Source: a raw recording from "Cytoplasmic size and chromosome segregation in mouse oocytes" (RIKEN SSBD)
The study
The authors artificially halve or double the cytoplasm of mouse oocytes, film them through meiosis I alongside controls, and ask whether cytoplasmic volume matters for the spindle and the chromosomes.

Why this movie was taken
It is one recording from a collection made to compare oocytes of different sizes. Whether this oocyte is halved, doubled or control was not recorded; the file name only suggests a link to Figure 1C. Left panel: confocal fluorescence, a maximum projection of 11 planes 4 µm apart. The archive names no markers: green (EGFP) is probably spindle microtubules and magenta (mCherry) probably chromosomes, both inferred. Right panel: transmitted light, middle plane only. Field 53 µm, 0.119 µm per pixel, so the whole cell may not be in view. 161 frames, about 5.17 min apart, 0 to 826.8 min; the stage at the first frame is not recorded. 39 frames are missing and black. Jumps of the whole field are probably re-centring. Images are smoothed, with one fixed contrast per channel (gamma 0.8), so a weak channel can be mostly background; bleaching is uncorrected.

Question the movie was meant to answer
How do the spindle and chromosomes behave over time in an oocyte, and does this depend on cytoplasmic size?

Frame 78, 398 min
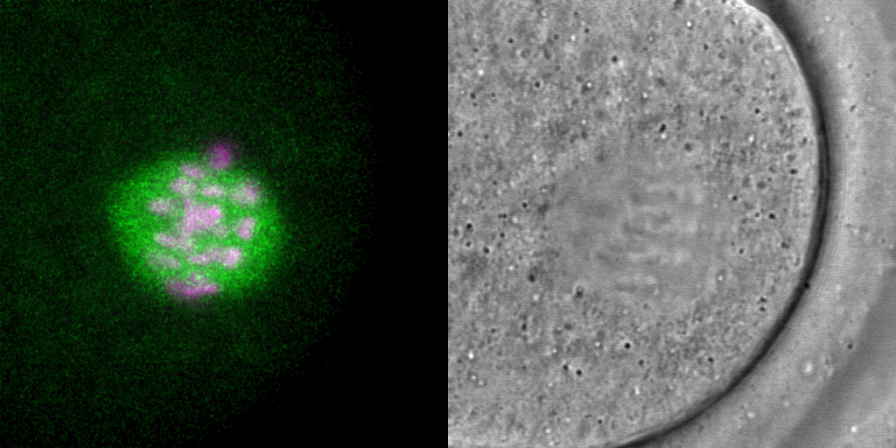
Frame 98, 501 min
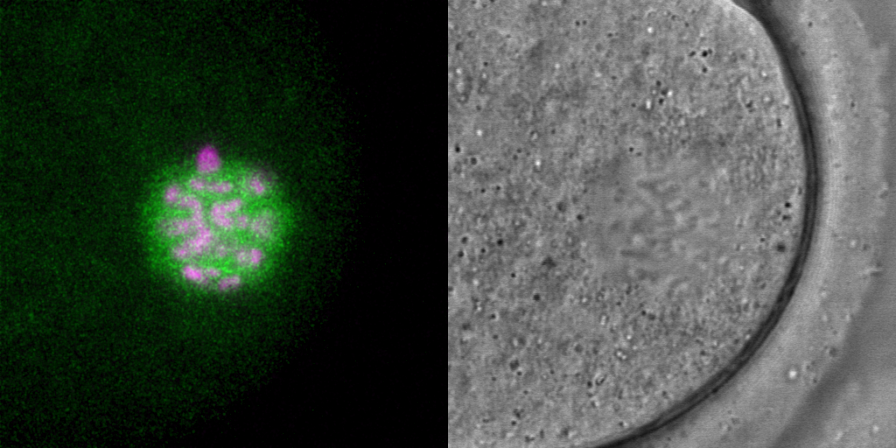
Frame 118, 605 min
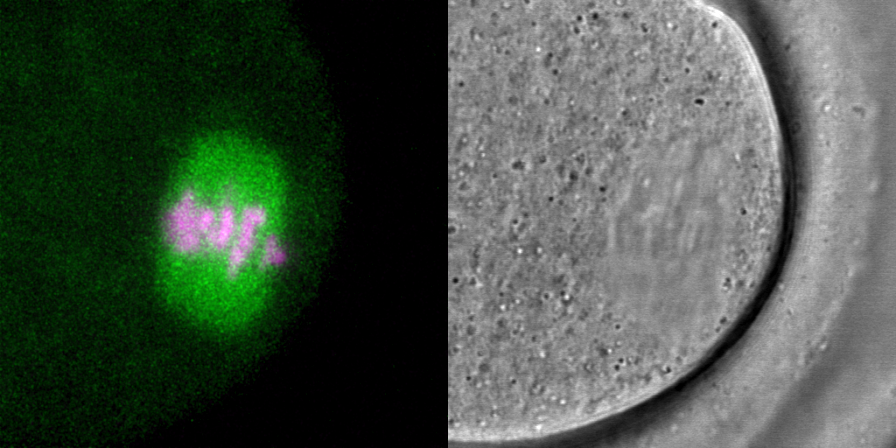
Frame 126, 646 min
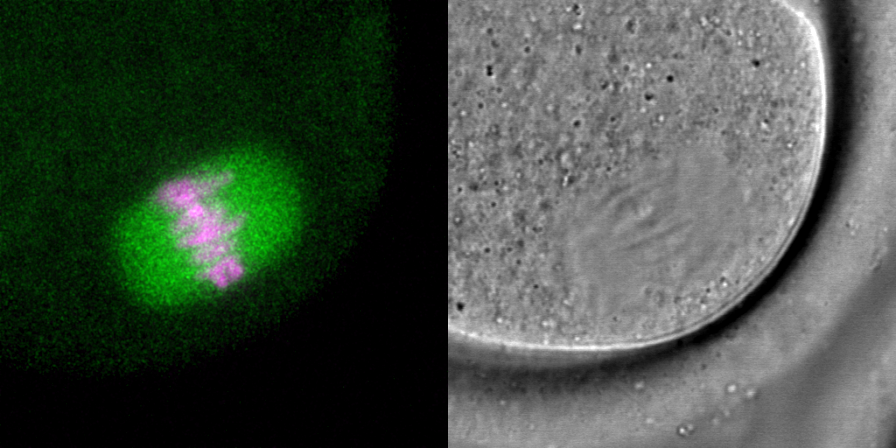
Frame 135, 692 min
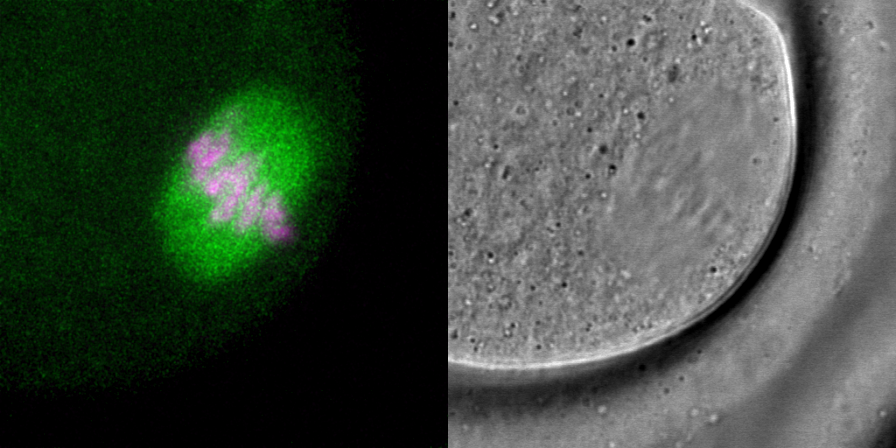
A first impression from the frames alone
A chromatin body sits outside the microtubule mass at the equator for over seven hours. Seen: a compact body lacking overlapping microtubule signal protrudes at the equatorial rim in many frames from 377 to 827 min, while most other chromatin overlaps microtubules. It is pulled in at times (near 620 and 770 min) and comes out again. It stays compact while other bivalents become elongated bars. Inference: it may be a bivalent without stable end-on attachment, a univalent, or a bivalent whose arms are pushed out past the spindle surface. It is the opposite extreme from the stretched strand at the other end of the plate, so one spindle seems to hold both an under-tensioned and an over-tensioned chromosome. A link to the late metaphase is only a guess, and identity through missing frames is not proven.

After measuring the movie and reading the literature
Chromosomes bulging out of an egg's spindle
In one mouse egg that had not divided when filming stopped, a round chromosome sat at or just outside the side of the spindle for up to three hours, and chromosomes reached the edge again later, but it was probably not the same one throughout, and two eggs that did divide also had chromosomes at the spindle edge.

Tests that came out against the claim or could not be run come first. From 548 to 672 min no readable frame (0 of 17) has its outermost chromatin peak outside the spindle contour. At a strict contour chromatin is outside in 22 of 30 frames at 357-537 min but in 3 of 38 afterwards, and the late count rises to 35 of 38 at a loose contour. Attachment, tension and checkpoint state cannot be tested without kinetochore markers or the raw stack.

What is seen: up to frame 69 the chromosomes ride on the outside of the microtubule ball (19 of 19 frames). As a bipolar spindle forms they move inside and one visible round body is left. From frame 70 to 105 it lies outside in 22, 29 and 30 of 30 readable frames at three contours, with about a third of the green found at typical chromatin. Unbroken on one side, that is 23 readable frames (about 145 min) at the middle contour and 9 (about 46 min) at the strict one. Later it is better called a plate tip at the spindle edge.

It is probably not one chromosome. A second round body sits 54-64 degrees round the rim in frames 99-105. Across missing frame 106, taking the second body as the later outer one needs 3.3 um of movement in total; keeping the first needs 8.1 um even after free in-plane rotation. Brightness points the other way and the spindle tips out of plane, so I put the handover at about 80%, from a single event.

Other movies: edge chromatin occurs in 3 of 3, a long-lived single outside body in 1 of 3 (L20). L30 and L22 have edge chromatin in 25 of 31 and 21 of 23 pre-anaphase frames; L22 keeps it on one side for 18 readable frames until just before anaphase. Strict protrusion is rarer there (1 and 5 frames), which is the part that still sets this cell apart.

Could the data handling produce it? A maximum projection of planes 4 um apart cannot create an outside position in frames 70-105, since green anywhere above or below would count as overlap. Smoothing and contour choice can create or remove the late one, dim edge microtubules may be missed, and missing frames limit identity.

The ordinary account, inferred, is peripheral bivalents kept from prometaphase and bulging past the spindle side. A univalent is unlikely from size; unstable attachment is not excluded. The nearest paper opened is PMC7253481, where chromosomes fall off Ndc80-deleted spindles; only the time course of this cell is left as new. The source paper could not be opened.

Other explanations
1) One bivalent without stable end-on attachment throughout (about 12%). For: low green, round, no anaphase by the end. Against: 0 of 17 outside in frames 107-131; handover residuals 3.3 vs 8.1 um; stays at the equator; L22 keeps a one-sided edge protrusion for 18 readable frames and still divides. Thin kinetochore fibres would not be seen, so it is not excluded. 2) Univalent (about 5%). For: round. Against: early area larger, not smaller, than neighbours (6.8 vs 4.6 um2; out-of-focus blur could enlarge it); PMC4507009 describes univalents oscillating between poles or sister-bioriented on the plate; neither oscillation is apparent here, though no univalent test was possible. 3) Projection and threshold effect as the full account (about 10%). For: late phase goes from 3/38 to 35/38 with the contour. Against: frames 70-105 give 22, 29 and 30 of 30. 4) Crowding or outward force across the spindle (about 8%, may combine). PMC11423871 reports repulsion perpendicular to the axis, but in meiosis II and inside the boundary; the wider L30 and L22 spindles also have edge chromatin, against simple narrowness. The claimed pairing with an over-tensioned strand was not tested.

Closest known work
Nearest opened: PMC7253481 (passages read), same laboratory, EGFP-Map4 and H2B-mCherry: some chromosomes fell off the microtubule mass in Ndc80-deleted meiosis I oocytes. There kinetochores fail and no stable bipolar spindle forms (0 of 58); here a bipolar spindle forms and the chromatin stays at its equatorial edge. What is left as new is only the time course in this cell (lone outside body, then probable exchange with a neighbour). Others, passages read: PMC11423871, chromosome repulsion perpendicular to the axis, meiosis II, inside the boundary; PMC4507009, tracked bivalents, hyperstretching and univalents; PMC3220673, one bivalent delays anaphase in half-volume oocytes, which makes the arrest idea plausible but does not test it; PMC7125192, 15-21% of control oocytes have chromosomes off the plate, a different displacement; PMC9066052, mitotic chromosomes beyond the spindle zone, somatic cells. PMC5797964 opened, no match. PMC6063951 opened, nothing relevant in passages returned. The prometaphase belt and size-dependent inner/outer positions are recalled from memory, not opened.

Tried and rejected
Cell diameter from the green edge (main 57-66, L20 55-61, L30 65-66, L22 57-80 um): partial arcs, poor fits in some frames, cannot assign halved, control or doubled. Late-phase blob shape: neighbours merge. 'Exactly one body outside' as a signature: count changes with contour, and bodies above or below the spindle are hidden by the projection. Channel bleed-through or merge artefact: red and green are independent. Link between edge chromatin and late metaphase: L30 and L22 have it before dividing.

